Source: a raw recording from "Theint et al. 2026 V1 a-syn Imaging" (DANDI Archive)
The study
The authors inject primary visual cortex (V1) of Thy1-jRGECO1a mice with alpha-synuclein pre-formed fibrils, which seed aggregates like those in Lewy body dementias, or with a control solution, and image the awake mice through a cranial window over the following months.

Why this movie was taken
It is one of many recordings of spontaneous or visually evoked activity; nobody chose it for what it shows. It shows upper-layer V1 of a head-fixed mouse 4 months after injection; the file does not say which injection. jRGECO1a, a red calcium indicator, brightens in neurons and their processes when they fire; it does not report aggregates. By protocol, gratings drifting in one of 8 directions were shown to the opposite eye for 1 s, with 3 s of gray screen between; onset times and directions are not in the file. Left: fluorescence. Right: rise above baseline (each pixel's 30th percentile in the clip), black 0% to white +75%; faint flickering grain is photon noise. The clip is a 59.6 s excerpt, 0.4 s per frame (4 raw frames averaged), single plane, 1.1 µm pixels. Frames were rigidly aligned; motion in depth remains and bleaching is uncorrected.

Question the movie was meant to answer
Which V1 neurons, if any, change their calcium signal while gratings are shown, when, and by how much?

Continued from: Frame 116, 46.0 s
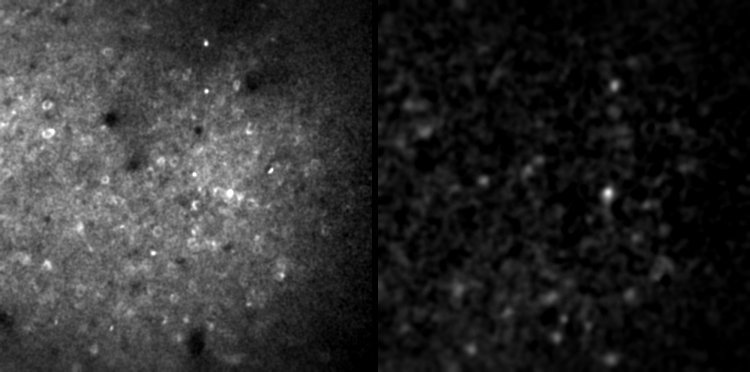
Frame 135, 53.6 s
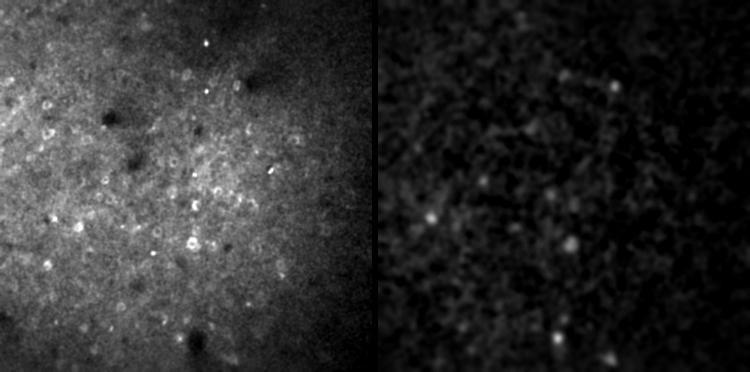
The network alternates between lulls and broad recruitment, with new neurons leading each time. Between lows at 46.8 and 47.6 s the neuropil returns briefly to baseline at 47.2 s, when the immediate neighbour of the ring-shaped neuron reaches the top of the scale and a small group beside it rises. Neuropil returns broadly at 48.0-48.4 s, with a lower edge cluster and a pair on the opposite side strongly raised. Both groups fade by 49.6 s, the field sinks again at 50.8 s, and little fires at 51.2 s.

Neuropil rises again by 52.0 s, and two ring-shaped neurons flash strongly by 52.4 s. Both are near baseline by 53.6 s; one keeps a faint ring, so calcium clearance explains its fall best.

The 48.4 and 52.4 s rises fall nine and ten grating cycles after the 12.4 s volley, strengthening the case for visual drive, though onsets remain unknown. The soma beside the lower blood vessel is stronger evidence: it fires at 45.6, 49.6 and 53.6 s and has now peaked in all fourteen cycles since 1.6 s, always at the same point. Firing in every cycle means it does not depend much on grating direction. The neuron by the upper vessel is also raised at 45.6 and 53.6 s, so several cells share this timing.

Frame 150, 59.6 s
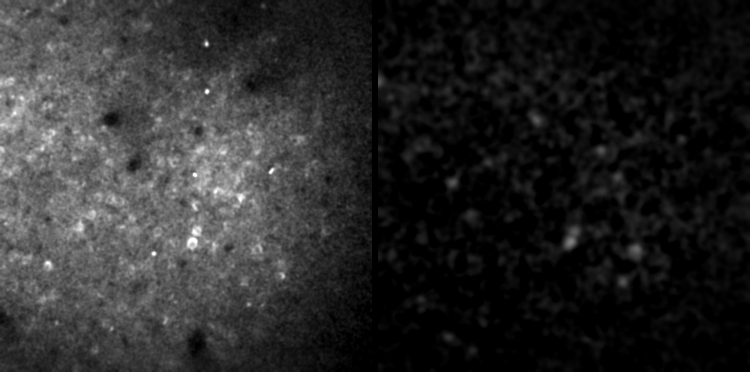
A scattered set of neurons fires once more, then the network falls back to brief bouts in a few cells. At 54.4 s at least eight somata are raised over only a faint haze, and the ring-shaped neuron below the middle climbs from roughly half scale to near the top, again at its usual point in the cycle. By 55.6 s most tissue is below baseline, yet an immediate neighbour of that neuron is strong. The neighbour's earlier bouts, at 19.6, 38.8-39.2 and 47.2 s, also came in or near lulls, so the two cells probably receive differently timed drive, although both are modestly raised at 59.6 s. A neuron toward the edge is strong at 56.8 s, at the top at 57.2 s, weaker at 57.6 s and nearly faded by 58.4 s, as expected for spiking followed by calcium clearance.

The soma beside the lower vessel fires at 53.6 s, has faded by 54.4 s and fires again at 57.6 s, completing a bout in each of the fifteen cycles of the clip. A neuron by the upper vessel and several others return with it. Brain motion repeating every 4 s could mimic this, but the field shifts sideways by less than half a micron and the compact spots show no comparable rhythm. Grating drive is the likeliest cause. Without onset times the clip cannot say whether these cells respond to the grating itself or to its disappearance.

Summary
Upper-layer V1 neurons integrate shared input in their dendrites, and spikes let in the calcium that brightens jRGECO1a. The neuropil signal swung between about 13% below and 15% above baseline, while changing, sparse sets of somata fired above it. These swings followed a four-second rhythm. Lulls came near 2.8, 7.6, 10.8, 14.8, 18.8, 23.2, 27.2, 30.8, 35.6 (weak), 39.6, 43.2, 47.6, 50.8, 54.8 and 59.2 s, with recruitment between them, strongest near 12.4-14.4, 20.4-22.0, 24.4, 28.4, 32.0, 37.2, 44.4-45.2 and 48.4 s. Compact spots dimmed less than the tissue in the lulls, so lost light does not explain them. A ring-shaped neuron below the middle fired strongly near 2.4, 10.4-11.2, 14.4, 22.0, 34.0-35.2 and 54.4 s. A soma beside the lower blood vessel fired in every cycle. Most bouts lasted under about two seconds, and many fell by half or more in one 0.4 s frame, as expected for this fast indicator (half-decay 0.11-0.18 s in these mice, PMC6181368).

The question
Many neurons changed with the grating cycle. About 60 of 139 active somata repeated at 4 s more than chance allows (one or two expected). Another grating recording of this mouse gave 18 of 43, and its black-screen recording 0 of 46, so the rhythm very probably comes from the visual display. The clearest cell, beside the lower vessel, peaked at 1.6 s and every 4.0 s after, in all 15 cycles, by 34-70%. Several others rose about 1.6-2.4 s into each four-second block counted from the clip's start, in most blocks. The ring-shaped neuron reached at least +75%, the display limit, starting at that point in only some cycles. Neuropil rises were about 5-15%, followed by a dip. Without onset times or directions, the movie cannot separate responses to the grating from responses to its offset, or test direction tuning. Without running or pupil records, movement triggered by each grating could also contribute.

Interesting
1. The vessel-side soma fired in every cycle, whatever the direction shown, while the ring-shaped neuron fired at a similar point in only some. The first may report onset or offset of any grating, and the second may be direction-selective. I am confident of the timing, less so of the cause. Aligning trials to onset and direction would test both.

2. Shared activity fell below baseline once per cycle, and a few cells, such as the ring-shaped neuron's immediate neighbour (19.6, 38.8-39.2, 47.2 and 55.2 s), fired mainly in or near these lulls. Inhibition or withdrawn input after a stimulus may quiet most cells and spare others. In other work, neuropil responds to gratings more reliably than single somata (PMC5519560). This is a guess; imaging inhibitory neurons with known stimulus times would test it.

3. Compact bright spots stayed nearly steady while neurons flickered. They may be lysosomes holding indicator, as jRGECO1a puncta colocalise with LAMP-1 in mouse V1 (PMC4846379), or autofluorescent lipofuscin. Spectral imaging and LAMP1 staining would tell these apart. Their steadiness helps separate calcium changes from lost light or motion.

